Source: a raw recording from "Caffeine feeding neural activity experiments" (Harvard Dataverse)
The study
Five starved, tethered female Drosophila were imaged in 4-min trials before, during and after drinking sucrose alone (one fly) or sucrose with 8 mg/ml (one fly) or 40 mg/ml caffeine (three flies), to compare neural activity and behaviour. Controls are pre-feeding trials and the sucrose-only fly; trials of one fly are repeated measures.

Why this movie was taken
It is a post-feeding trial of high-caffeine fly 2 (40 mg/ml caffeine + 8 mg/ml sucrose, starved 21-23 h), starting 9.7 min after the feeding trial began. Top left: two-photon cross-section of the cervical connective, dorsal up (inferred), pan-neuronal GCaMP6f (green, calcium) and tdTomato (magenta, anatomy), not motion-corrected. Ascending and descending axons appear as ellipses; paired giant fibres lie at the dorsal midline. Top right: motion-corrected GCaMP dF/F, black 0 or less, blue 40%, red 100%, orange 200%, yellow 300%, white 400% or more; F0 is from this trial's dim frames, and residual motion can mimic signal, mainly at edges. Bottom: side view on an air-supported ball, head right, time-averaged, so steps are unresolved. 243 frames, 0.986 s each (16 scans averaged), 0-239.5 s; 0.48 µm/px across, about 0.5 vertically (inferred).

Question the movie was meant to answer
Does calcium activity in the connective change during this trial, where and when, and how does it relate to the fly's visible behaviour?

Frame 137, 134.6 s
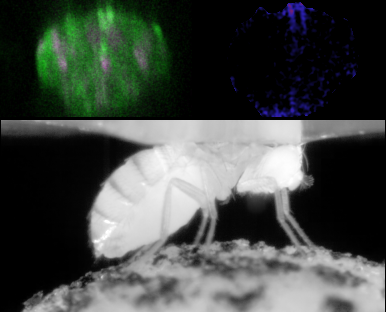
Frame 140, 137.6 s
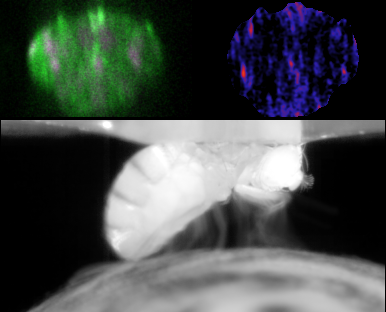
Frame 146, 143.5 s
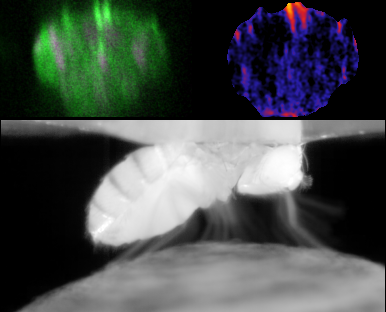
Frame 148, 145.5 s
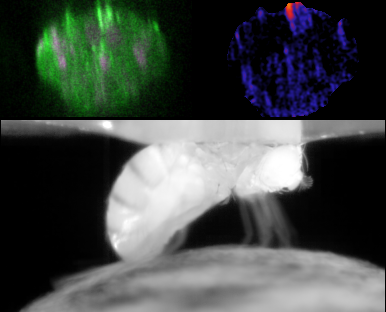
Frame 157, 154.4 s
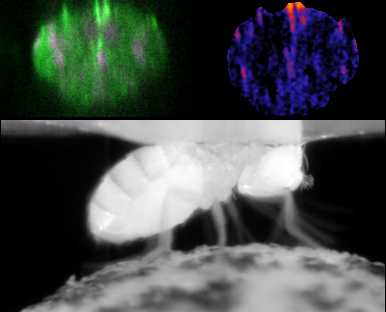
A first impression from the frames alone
A calcium state in the dorsal midline strands outlasts movement and is absent from early pauses. Seen: at 0-61 s and 81-102 s the standing fly shows no strand standing out in dF/F beyond a faint dorsal spot. In later pauses (134.6, 197.9, 204.9, 239.5 s) a dorsal strand signal stays visible while the interior falls to sparse speckle. My notes measured about 25-40% above early standing relative to tdTomato. At the end the strands fall over several seconds while the legs stay planted; GCaMP6f's own decay is faster than that, and the post-192 s pause lasts about ten seconds. Inference: a small set of axons keeps firing after bouts, as a lasting arousal, posture or bodily-state signal, or calcium is cleared slowly in those axons. Caffeine could prolong either, but this trial cannot attribute it.

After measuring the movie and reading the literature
Two neck nerve strands stay bright after walking
In one fly, a pair of nerve-fibre strands along the top of the neck kept a raised calcium signal in all four standing pauses after long walking began, while most of the other fibres fell back to near rest within about two seconds.

The decisive tests could not be run: pre-feeding trials and identified axons were not available, so cause and cell identity are untested.

When this fly stops walking, most of the neck connective is near rest within about two seconds. A pair of GCaMP-rich strands at the dorsal midline is not. In 4 of 4 standing pauses after the long bouts begin near 103 s, the left strand stands 34-70% and the right 14-28% above early pauses, relative to tdTomato. The interior differs by 1-5% and the giant-fibre discs just below are essentially unchanged. Two deeper midline patches rise 7-16%, so the change is strongest in, but not confined to, the strands.

Section movement is the main artefact to fear. At 30-34 s the section jumped about 8 px while the fly stood, and the ratio did not change. Most late pauses lie beyond the range that tests, and small tdTomato changes at the dorsal rim show that registration is imperfect, so about 10% stays with artefact. Averaging 16 scans per frame blurs fast events but cannot create a difference lasting seconds; the dF/F panel's F0 and clipping were avoided by using raw ratios. A single optical section cannot rule out a small shift along the axons.

The mechanism is less secure. One of three measurable late pauses is flat for ten seconds (-0.003±0.006 per s); the other two fall. Two of two early rises of similar size, after brief movements, were near baseline about 4 s later, which favours continued input over slow clearance, but on few events. As movement resumed at 203-210 s the strand dipped while the interior rose. Visible proboscis extension does not explain the signal; posture might.

Five other movies from four flies show no ten-second plateau or early-to-late step (0 of 5). In 5 of 5 the strands kept more of their pre-stop excess than the interior, with the interval excluding zero in 4. That comparison is soft: strands were matched by eye, follow walking weakly there, and in one fly other patches kept as much. One sucrose-only fly shows this weaker form, so it does not require caffeine; whether caffeine prolonged the plateau is open.

The nearest paper opened, Chen et al. 2023, reports ascending axons that integrate proboscis extensions over more than 10 s; Aymanns et al. place walking-coding descending axons dorsally and rest-coding ones medially. The source-paper passages report walking-related fluctuations and late caffeine waves. What is left as new is a dorsal midline strand signal outlasting walking in one fly. Pre-feeding trials, longer pauses and identified lines in this tract would decide whether it is a state signal.

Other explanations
1. Section shift, tilt, focus or registration error (10%). For: late pauses sit 8-13 px higher, mostly beyond the tested range; the strands lie at the dorsal edge, where tdTomato also rises in the late/early map; the dorsal-right patch falls; tdTomato match drops from 0.995 to 0.981 by the last pause. Against: stable strand tdTomato, no change with the 8-px jump, and flat giant fibres and interior.
2. Slow calcium clearance after a large load, with or without caffeine (20%). For: 2 of 3 late pauses fall over seconds, and the bouts before them were longer. Against: the flat pause and the fast return after brief rises.
3. Proboscis extension coded by integrating ascending axons (10%). For: proboscis blur occurs in parts of the late pauses; within early pauses it correlates weakly with the left strand (r = 0.30). Against: repeated extensions at 31-57 s left it near baseline, the 193-199 s plateau had none, and at 235-240 s the signal fell during continuous extension. Extensions hidden by walking legs cannot be scored.
4. Posture difference between early and late standing (10%; legs placed differently). Not excluded.
5. Caffeine as the cause: not testable here. The sucrose fly shows midline activity outlasting the interior, but not this plateau, so prolongation by caffeine stays open.

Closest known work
Nearest: PMC10076225 (Chen et al. 2023; opened, passages): imaging of ascending axons in behaving flies; most encode walking or rest, and a proboscis-extension class integrates events over more than 10 s. Same: slow, integrating axon signals. Left as new: a dorsal midline strand raised after walking, and not explained by visible extensions.
PMC9605690 (Aymanns et al. 2022; opened, passages): walking-coding descending axons lie across the dorsal connective, rest-coding ones medially; slow indicator decay (GCaMP6s) is treated as a confound. No state outlasting bouts in the passages read.
PMC9411199 (Hermans et al. 2022; opened, passages): source experiment; late caffeine waves with sustained giant-fibre activity. Differs in time, axons and size.
PMC6197219 (Chen et al. 2018; opened, passages): dorsal 'moonwalker' ascending pair imaged in the connective as transient events.
PMC10168698 (walk-related brain state; not opened, abstract opening only).

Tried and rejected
- Trusting the dF/F panel alone: it clips below zero and takes F0 from this trial's dim frames; the raw GCaMP/tdTomato ratio was used instead.
- Giant fibres as the source: the discs below the strands did not change.
- Section position within the tested range as the cause: no dependence.
- Proboscis extension as the sole driver: dissociated both ways.
- Walking in the previous 30 s as a general predictor: no consistent relation across sucrose-fly pauses.
- Strand-only persistence as a general rule: other patches matched or exceeded the strands in high caffeine 1, and the ventral patch did in the main movie when early brief bouts are included (0.77 v 0.74).
- A check's registration stopped on an unsupported argument and was replaced in a check.
- Searches on persistence after walking, octopamine or peptide axons and caffeine calcium stores found nothing closer.

